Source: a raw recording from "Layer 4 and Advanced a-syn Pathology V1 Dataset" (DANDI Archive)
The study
Alpha-synuclein preformed fibrils, which seed Lewy-like aggregates, were injected into mouse primary visual cortex (V1), and neuronal calcium was imaged there in vivo. The collection follows layer 4 activity 3-6 months after injection and, in another mouse line, activity at an advanced stage of pathology.

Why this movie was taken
It is one of many runs, here a visual stimulation run (labelled DG, read as drifting gratings) in live Scnn1a-Cre:GCaMP8s mouse 1085, 5 months after injection. Whether this mouse got fibrils or was a control is not stated. Two-photon imaging shows GCaMP8s, targeted mainly to layer 4 excitatory neurons; it brightens when they fire and does not label aggregates. Left: fluorescence. Right: dF/F of the same field against each pixel's 30th percentile in this clip, 0% (black) to +84% (white); fine speckle is noise, embossed edges are tissue motion. The clip is a 59.6 s excerpt (raw frames 597-1196 of 1500, recorded at 10 Hz), 4 raw frames averaged per movie frame (0.4 s), rigidly aligned and lightly smoothed. Stimulus times and spatial scale are not recorded. The recording was not chosen for its content and may be uneventful.

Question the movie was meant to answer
Which cells in this field change in calcium signal during the visual stimulation run, when, and do they change together or separately?

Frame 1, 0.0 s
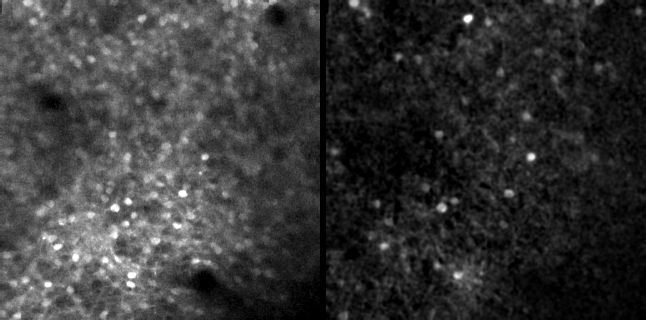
This is layer 4 of mouse visual cortex, where excitatory neurons receive thalamic input carrying signals from the eye and pass it mainly to layer 2/3. When such a neuron spikes, calcium enters through voltage-gated channels and binds GCaMP8s; the signal rises quickly and fades over roughly a second or less as calcium is cleared, so each 0.4 s frame blends spikes fired close together. In healthy V1, a drifting grating drives neurons tuned to its orientation and direction, while shared inputs and arousal can recruit many cells together. Fibril-seeded synuclein could disturb this balance, but this mouse's treatment is unknown and aggregates are unlabelled.

The somata are packed most visibly in one lower region, among dark, unlabelled gaps that are probably blood vessels; the uneven labelling may reflect expression, depth or vessel shadowing. Somatic activity is sparse: about fifteen scattered somata stand clearly above their surroundings, the strongest far apart. The neuropil is mildly raised across the field, roughly 10% above its quiet level, so many dendrites and axons are probably active too, most clearly around one active cell near the lower vessel. Several cells bright in raw fluorescence show little dF/F, so resting brightness does not equal firing. Whether a grating is on cannot be told.

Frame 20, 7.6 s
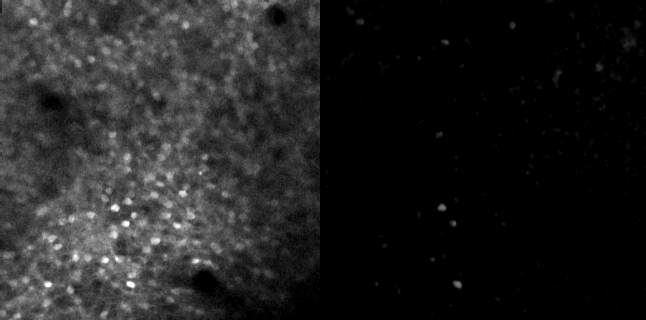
The layer 4 network has passed through two shared bursts, with a deep silence between them, and is now nearly silent again. The opening activity swelled into a broad neuropil rise at 0.8 s, then collapsed; at 2.0 s almost the whole field lay below baseline and very few somata were active. The second burst built from 3.2 s, peaked across most of the field at 3.6-4.0 s as several cells fired strongly, and was near baseline by 6.0 s. That fits common input, perhaps thalamic drive or an arousal shift, exciting dendrites and axons while few somata spiked hard. Dark spots at 4.8-5.2 s come with slight tissue motion, so they are weak evidence for silent somata.

Within this event cells kept separate timing. One central neuron, active at the start, fired again by 2.4-2.8 s, just before the broad rise, and stayed bright through 5.2 s, probably by continued spiking, while a cell below it faded sooner. As the neuropil fell, an upper-region neuron fired strongly near 6.0 s, together with a neighbour of the central cell and a soma near the lower vessel; all three are now dimming. The vessel-side soma is not the one seen at 0.0 s but lies beside it.

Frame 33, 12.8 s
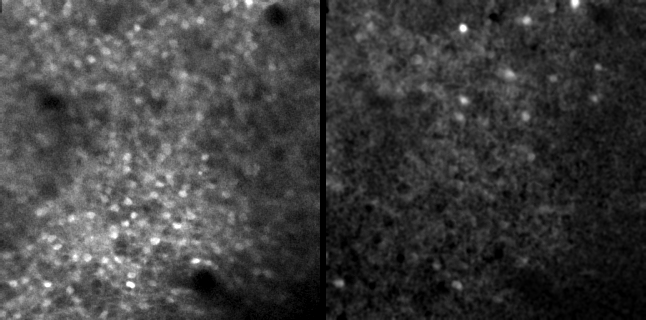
After a weak, brief neuropil rise near 8.4 s, layer 4 has entered a second population event, with a different set of leading cells. The central soma active at the end of the first burst strengthened slightly with that rise, but had dimmed by 9.2 s and was silent by 9.6 s. The next rise began at 10.0 s, and by 10.8-11.2 s strong somata had appeared mainly in the sparser upper region. They stayed bright as the neuropil dropped to baseline at 11.6 s. At 12.0 s others there joined, with raised neuropil around them, and by 12.8 s the neuropil was up across much of the field.

The cells overlap but are not in step: two early responders are already dimming, a top-edge cell stays bright, and a later recruit is now among the strongest. The soma by the lower vessel has weakly reactivated. This fits shared input exciting many processes while only some neurons fire strongly, perhaps those tuned to a new grating, though stimulus timing is unknown. The tissue is steady at 12.8 s, so this diffuse rise is more likely activity than motion.

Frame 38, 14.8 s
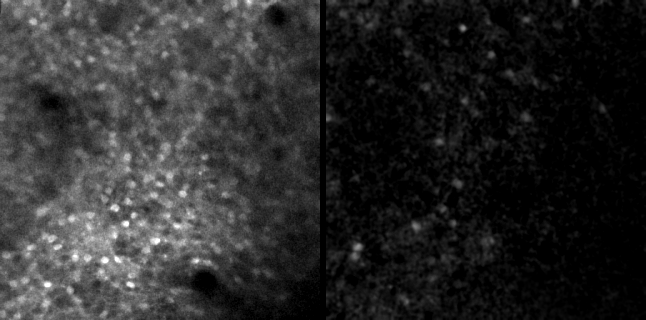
The second population event has ended, and activity moved to different cells as it waned. The upper-region somata that led it mostly dimmed by 13.6 s, including the top-edge cell. The late recruit stayed bright through 14.0 s, probably by continued spiking, and a neighbour beside it joined briefly at 13.6 s.

The neuropil then rose again at 14.0-14.4 s, now mainly in the densely labelled lower region, with several somata there. At the lower left one soma brightened first and an adjacent one was clear by 14.4 s. A few more scattered cells, including some in the centre, followed. This looks like a smaller, regional wave of recruitment, perhaps local circuit activity or input to differently tuned cells. However, embossed edges and streaks show tissue motion, so the diffuse rise is less secure than the compact somata that persist over several frames.

By 14.8 s the neuropil is near baseline, while those somata still carry fading calcium signals.

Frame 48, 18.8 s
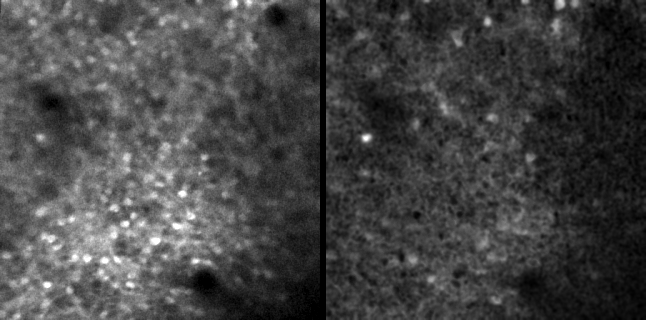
Layer 4 has passed through a near-silent gap and is entering a third population event, again led by different cells. As the lower-region somata faded, an upper-region neuron and a central one brightened to about 16.0 s and then dimmed; by 16.4-16.8 s only weak scattered somata remained. The diffuse signal at 15.6 and 17.6 s is embossed, so tissue motion shapes its texture, but total fluorescence also rose at 15.6 s, which sideways motion alone would not produce; a brief rise in neuropil activity is likely, although a focus change could contribute.

The third event began at 17.2 s with a moderate neuropil rise, strongest in the upper right, as a top-region neuron switched on; that neuron was bright by 17.6 s. By 18.0 s a soma beside the left vessel, barely visible at rest, had become one of the two strongest responders, probably through a burst of spikes, and it stays bright while the top cell fades. Top-edge cells are also strengthening.

By 18.8 s the neuropil has climbed further across most of the field except the far right, probably from shared input to many dendrites and axons. Some dark spots are likely somata that did not fire, though the softer raw image suggests a focus shift could contribute.

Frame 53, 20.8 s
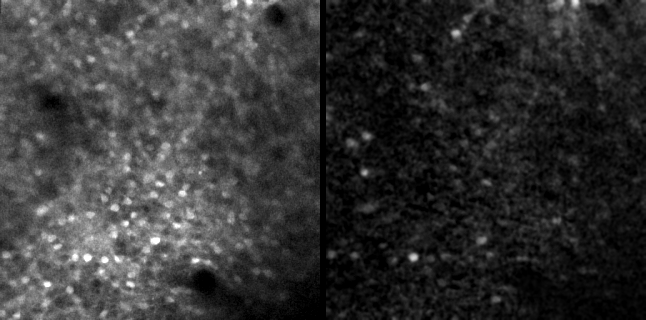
The third population event had a second, stronger phase before it decayed. The broad neuropil signal fell somewhat by 19.2 s, then climbed to its highest level so far at 20.0 s, about 24% above the field's quiet level, and was falling at 20.4 s. Embossed edges show that the tissue moved at 20.0 s, but sideways motion would not brighten the whole field while the dark lower vessel stays nearly unchanged, so most of this rise is probably activity in dendrites and axons.

Activity passed among layer 4 neurons meanwhile. The soma beside the left vessel declined gradually from 18.8 s, probably as its spiking slowed. An adjacent cell became visible at 20.0 s, and a soma just below them, weakly active since 18.8 s, reached its peak at 20.0-20.4 s. In the densely labelled lower region, one soma climbed over more than a second to a peak at 20.4 s, more like accumulating calcium from repeated spikes than a single brief burst. A second strengthened most at 20.4 s and fell sharply by 20.8 s. These overlapping but unequal time courses suggest shared drive with cell-specific firing.

Now the neuropil is much lower, but an upper-region soma is brightening and top-edge cells remain active.

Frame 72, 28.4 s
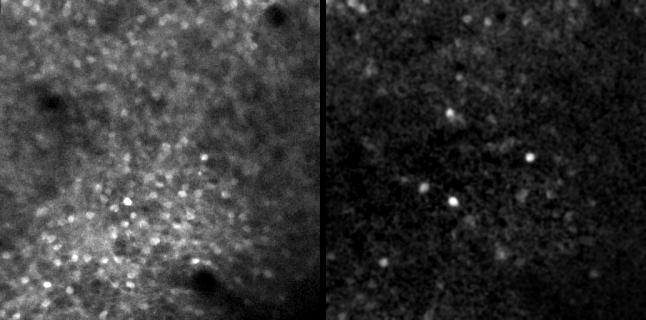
Layer 4 fell nearly silent after the third event, stirred weakly near 24.0 s, and by 27.2 s had begun a fourth population event, with strong firing again confined to a few cells. At 22.0-22.8 s only faint signals remained, including the top-edge cells; the raw image stays sharp, so this quiet is probably real. From 23.6 to 25.2 s the neuropil rose modestly, most to the right, with scattered weak somata, among them one beside the left vessel. By 26.0 s almost the whole field was at or below baseline; the raw image is softer here, so a focus change could deepen that drop.

By 27.2 s the neuropil was up across most of the field. Two neighbouring somata in the dense central region and one at the lower left were active, and a top-region cell was bright. The neuropil peaked at 28.0 s and has since fallen. The central pair strengthened, the lower neuron most and for longest, and a right-central neuron went from silent to very bright. An upper-central patch sharpened into a distinct soma, and the top cell dimmed.

Broad input probably excited many dendrites and axons first, with continued spiking then building calcium in selected neurons. In the third event, strong somata preceded the neuropil's peak but not its onset.

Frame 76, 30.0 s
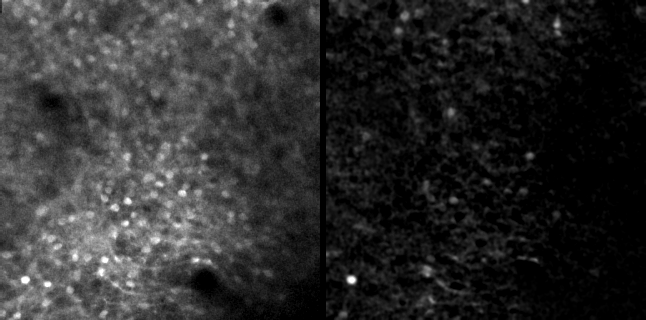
The fourth population event is dying away, and layer 4 activity has passed to a different neuron. At 28.8 s the neuropil rose again briefly, mostly in the upper and right parts of the field, and a neuron near the upper-right vessel became bright. By 29.2 s that diffuse signal had gone, while the neuron stayed active before fading.

The event's leading cells decayed separately. The lower central neuron dropped first, by 28.8 s, while its neighbour held on and the right-central neuron stayed strong through 29.2 s. The upper-central soma dimmed more gradually, so its firing probably tapered off rather than stopping at once.

A lower-left soma, distinct from the one active earlier, switched on at 29.6 s and is now the strongest responder, while most of the field is near or below baseline. Strong firing therefore does not require a concurrent broad neuropil rise. Streaks across the lower region indicate tissue motion, which may also deepen the drop on the right, but this compact soma brightens over two frames.

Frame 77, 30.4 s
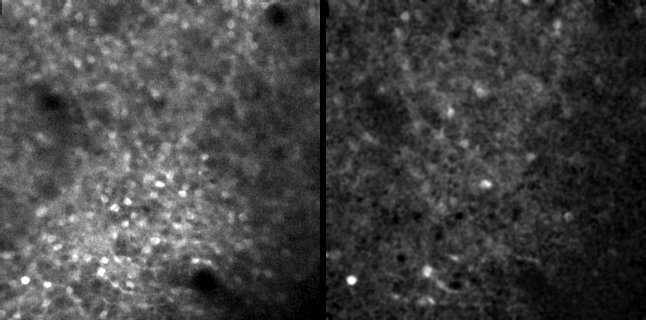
Layer 4 appears to be entering a fifth population event less than a second after the fourth waned, with one central neuron now firing strongly. That cell was only faintly above baseline at 30.0 s and is now among the brightest, probably after a short burst of spikes. Over the same 0.4 s the neuropil rose across most of the field, least toward the far right, as expected if shared input excites many dendrites and axons.

The upper-central neuron, which had been dimming, has strengthened again, and a broader, softer patch above it has appeared, perhaps a slightly out-of-focus soma. A soma in the lower region is also brighter. The lower-left neuron stays strong, so its activity spans both states, while the right-central neuron keeps fading, so it was not re-recruited.

Dark spots in the dense region are probably somata that did not fire, but a focus shift could deepen them and add to the diffuse rise.

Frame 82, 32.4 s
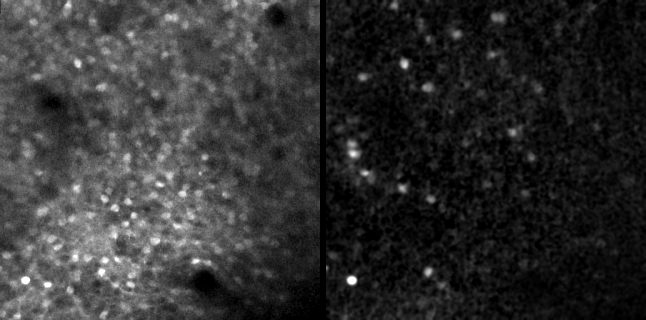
The fifth event's diffuse phase faded slowly, while layer 4 shifted to sustained firing in a scattered set of neurons. The broad neuropil signal fell from its 30.4 s peak but stayed moderately raised through 32.0 s, and only now is it approaching baseline. The central neuron that led at 30.4 s stayed bright through 30.8 s, then dropped sharply.

A neuron above the left vessel switched on within one frame at 30.8 s and is still bright. Two adjoining somata below that vessel were clear by 31.2 s. Three more, forming an arc toward the dense region, strengthened to about 32.0 s and are now fading slightly. The farthest was faintly visible before the one next to it, so this was not a simple wave passing from cell to cell; shared input with cell-specific timing is more likely.

The lower-left neuron has stayed bright for almost 3 s, longer than GCaMP8s decay alone should allow, so it is probably still spiking. These overlapping, prolonged responses could reflect a grating that suits these cells, but stimulus timing is unknown.

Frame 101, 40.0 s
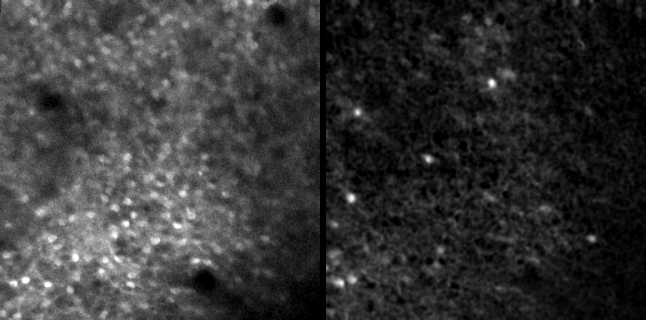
Layer 4's scattered sustained firing has run its course, and after a near-silent gap a largely different set of neurons is now active. The lower-left neuron stayed strong through 33.6 s and was much dimmer by 34.8 s. The pair below the left vessel held on longer, with the lower cell still bright at 36.0 s, so probable repeated spiking ended at different times in different cells. As the neuropil rose modestly at 36.0 s, the middle arc cell strengthened, the farthest dimmed, and two somata just beyond it became clear.

At 37.6-38.0 s the field was below baseline with only two or three somata still visible. A broad neuropil rise then arrived within one frame at 38.4 s, with several weak somata; it is larger than tissue motion would explain, although edges are embossed by 38.8 s. Strong somatic firing followed it, from 39.2 s. Broad rises have now recurred roughly every four seconds since the start, a pacing that would suit a regular grating sequence, though stimulus times are unknown.

At 40.0 s compact somata stand out beside the left vessel, in the upper-central and central regions, and farther down the left side. The lower-left neuron has reactivated alongside an adjacent cell, consistent with shared drive selecting a new mix of neurons.

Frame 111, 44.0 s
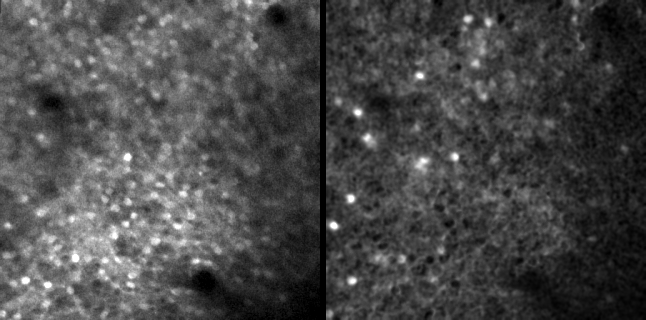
Layer 4 has entered another population event, but a few left-side neurons kept firing through the quiet period before it. The upper-central and central somata dimmed by 40.8 s, and by 41.2 s most of the field was below baseline. The cell beside the left vessel and two farther down that side nevertheless stayed bright; the lowest strengthened. Four seconds of signal outlasts GCaMP8s decay, so these cells were probably spiking repeatedly, perhaps under sustained input that suits them.

Recruitment resumed by 42.8 s in a soma below the left vessel and a compact central patch, probably adjoining somata with nearby processes, as neuropil began rising in the upper and central regions. An upper soma and a central one joined at 43.2 s and strengthened by 44.0 s, alongside a top-region pair, while a cell below the central one was only transiently active.

Neuropil is now up across most of the field, least toward the far right. Shared input with cell-specific firing still fits, although a focus shift may exaggerate the diffuse drop and rise.

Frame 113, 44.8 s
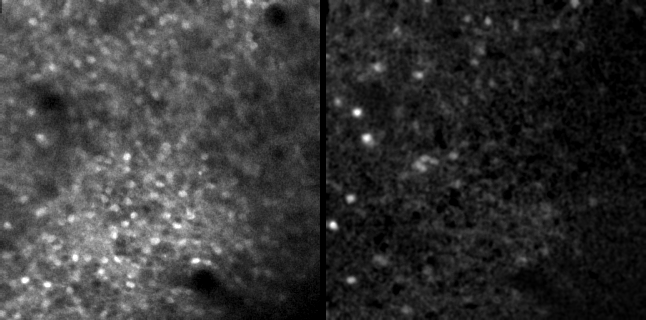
The latest population event is waning within a second of its broad phase, leaving layer 4 activity mainly in the left-side neurons that were already firing before it. The neuropil dropped across the field at 44.4 s and by 44.8 s has lost more than half its rise, though it is not yet back at baseline. The central neuron that had just joined dimmed sharply and the top-region pair faded, as expected after brief bursts, while the upper soma declined more gradually.

The cell beside the left vessel and the one below it remain bright, so they are probably still spiking. The two farther down that side persist, but the upper one is weaker. As surrounding signal falls, the central patch resolves into a curved cluster of adjoining spots, supporting the earlier reading of several neighbouring somata active together. A soma above the left vessel is newly brightening against this decline, so an individual neuron can be recruited while the shared drive is falling.

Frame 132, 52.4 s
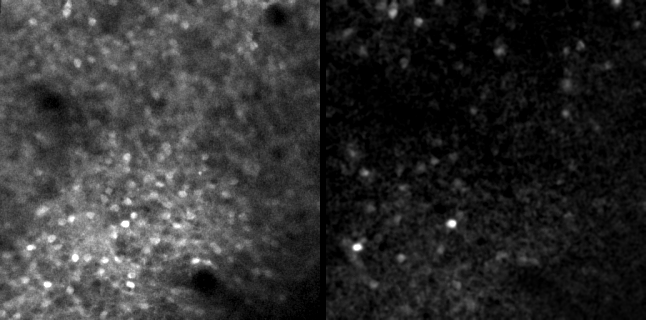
Layer 4 fired another broad population event, fell into a quiet spell, and has restarted mainly through two lower-region neurons. As the neuropil rose from 46.0 s, a top-edge cell and two somata above the left vessel were already strong. Many others switched on together at 46.4 s, and by 47.2 s the neuropil was up across much of the field, with central somata and one in the right upper region strong, consistent with shared input driving only selected cells hard. The cell beside the left vessel dimmed unevenly from 46.0 s to about 48 s, and the one below it stayed bright through 47.2 s, probably by continued spiking. Most had dimmed by 48.8 s.

At 49.6-50.0 s most of the field was at or slightly below baseline, a shallower trough than the one near 41.6 s. Faint upper somata persisted through it.

From 50.4 s a lower-left soma, and by 50.8 s one in the dense region, became intensely active and also bright in raw fluorescence. The lower-left cell differs from the one active at 44.8 s; a faint streak below it may be a process. Neuropil recovered mainly in the lower region, so recruitment looks regional. Both somata remain bright at 52.4 s, suggesting repeated spiking.

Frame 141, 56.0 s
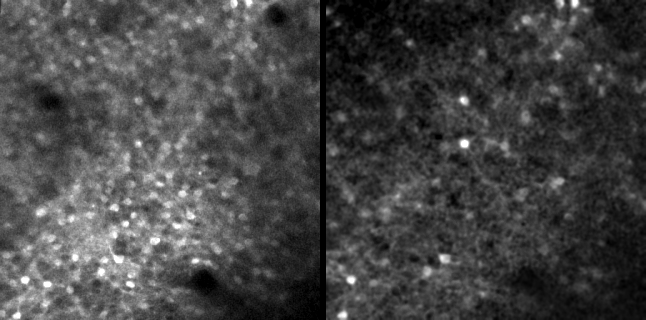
Layer 4 quietened again and is now in another broad population event, led by neurons other than the two that restarted activity at 51.2 s. Those two lower somata dimmed together, the dense-region cell slightly ahead. By 53.6 s both were much weaker and most of the field lay at or just below baseline, so their probable repeated spiking had stopped or slowed sharply; a focus shift may deepen this shallow drop.

A central neuron was faintly active by 54.4 s, during a modest diffuse rise. It kept brightening as that rise subsided at 54.8 s, and was strong by 55.2 s. This steady climb suggests calcium building through successive spikes, ahead of the wider network.

By 56.0 s the neuropil is up across most of the field, least at the upper left. A soma above the central one, a top-edge pair beside the upper-right vessel, two adjoining dense-region cells and two at the lower left have joined. Fine threads in the neuropil are probably active dendrites or axons, fitting shared input with selective somatic firing.

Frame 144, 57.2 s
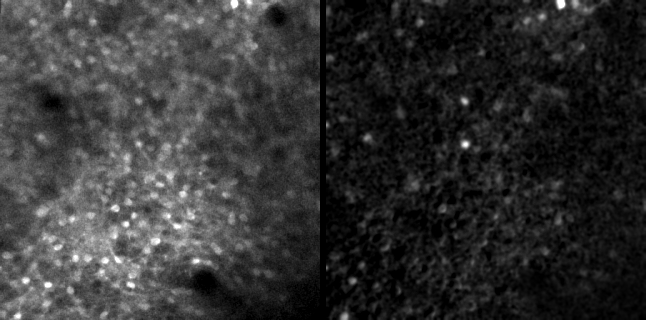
The population event is subsiding, and layer 4 activity is narrowing to a few neurons that outlast it. The neuropil dipped at 56.4 s, recovered slightly at 56.8 s and has lost more than half its height by 57.2 s, where embossed texture in the dense region shows some tissue motion.

The recruited cells separated as they decayed. Of the two adjoining dense-region cells, the lower had nearly gone by 56.8 s and the upper followed by 57.2 s. A cell to the right of the central neuron peaked only briefly at 56.4 s. One lower-left soma was strongest at 56.4 s and has since halved, while the other, dimmer, holds level, so their spiking probably slowed at different times. The central neuron, strong since 55.2 s, is only slightly weaker, so it is probably still spiking; the soma above it peaked at 56.8 s and is now fading faster. In the top-edge pair, one cell grows intensely bright as its neighbour drops, so joint recruitment did not mean equal duration.

A soma below the left vessel strengthened modestly as the neuropil fell, another late recruit with its own timing.

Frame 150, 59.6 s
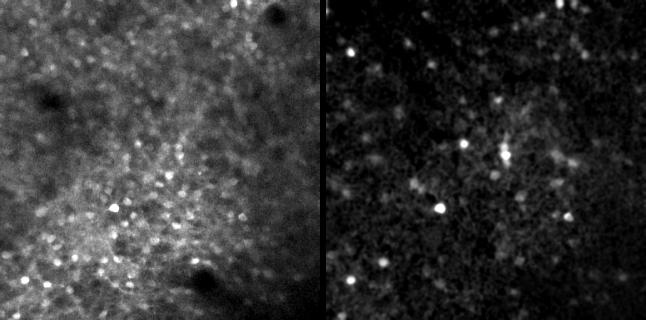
Layer 4 fell almost silent and then fired one more population event, which re-recruited some cells from the last one and added others. By 57.6-58.0 s most of the field was below baseline, perhaps partly through a focus shift. The bright top-edge cell persisted, as did weak signals in the central neuron and the soma above it.

By 58.8 s the neuropil was up across most of the field, least at the far right. The central neuron and one lower-left soma had brightened again, so they probably resumed spiking, while the soma above the central neuron recovered only slightly before fading. An upper-left soma joined and strengthened. A dense-region soma, faint at 58.8 s, became intense by 59.2 s, probably through a spike burst, as an elongated group right of the central neuron, probably adjoining somata, switched on.

The neuropil is now falling while these somata stay bright and a right-side cell strengthens. Across the clip, somatic onsets have clustered at about four-second intervals, as a repeating stimulus sequence could produce, but membership, onset and duration remain cell-specific.

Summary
Layer 4 excitatory neurons receive thalamic visual input and local cortical excitation. Spiking admits calcium, which GCaMP8s reports in somata, while the neuropil sums many dendrites and axons. The network alternated between sparse firing, population events and near-silence, and the alternation was paced: neuropil and somatic onsets recurred about every 4 s, with some jitter. Broad neuropil rises peaked near 0.8, 3.6, 12.8, 18.8-20.0 (the largest), 28.0, 30.4, 40.4, 44, 47.2, 56 and 59.2 s, with weaker ones near 8.4, 14.4, 24, 36 and 52 s, and mostly faded within one to two seconds. Each brought strong firing in only some somata, and the leading cells changed from event to event. Some neurons outlasted them: one lower-left cell stayed bright for about 4 s from 29.6 s, left-side cells from about 39 to 46 s, and two lower-region cells from about 50.4 to 53.2 s. Quiet was deepest near 2.0, 22, 26 and 58 s. Shared input with cell-specific firing fits best. Tissue motion and focus shifts distort some frames, but sideways motion cannot account for the field-wide brightening.

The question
The movie largely answers it. Of 186 somata with a clear response, most were strong in only one or two of the roughly 4 s cycles, and about 72% of somatic onsets fell in one half of the cycle, so cells are recruited together in time but in changing groups. At 18.8 and 30.4 s the neuropil is broadly raised while few somata are strong. At 45.6 s left-side neurons persist after the broad signal has gone, and at 59.6 s several cells stay bright as it falls. Onsets and durations differ within events, so this is overlapping recruitment, not lockstep. Another grating run from this mouse shows the same 4 s pacing and its spontaneous run does not, so the pacing probably comes from the stimulus; grating runs from two other mice did not show it clearly. Without stimulus times, responses still cannot be assigned to particular gratings. Treatment is unknown, so nothing here bears on synuclein.

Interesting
First, the 4 s pacing with changing membership is what a sequence of gratings should produce in a layer where other work finds about 90% of neurons grating-responsive (PMC7092962). I am fairly sure of the pacing, moderately sure of its cause; stimulus logs would settle it. Some neurons recur: a dense-region soma active at 0.0 s is intense again at 59.6 s, and a lower-left cell is bright at 30.4, 44.8 and 59.6 s. They may share a preferred grating or be generally excitable; aligning traces to stimulus identity across repeats would tell.

Second, somatic firing and neuropil rises are partly uncoupled: central firing preceded the broad peak near 56 s, and left-side firing outlasted the one at 44 s. In layer 2/3, neuropil responds to gratings more reliably than single somata (PMC5519560), so the rises may mark shared input and the somata its selective readout. I am moderately sure; neuropil-subtracted traces with a calcium-independent structural channel would exclude focus shifts, and running and pupil records would test arousal.

Third, a curved thread beside an active lower-region soma at 30.4 s may be its calcium-filled process; a similar thread appears there near 24 s, when that soma is also active. I am unsure, because motion can create edges; faster, higher-magnification imaging with depth stacks could establish continuity.

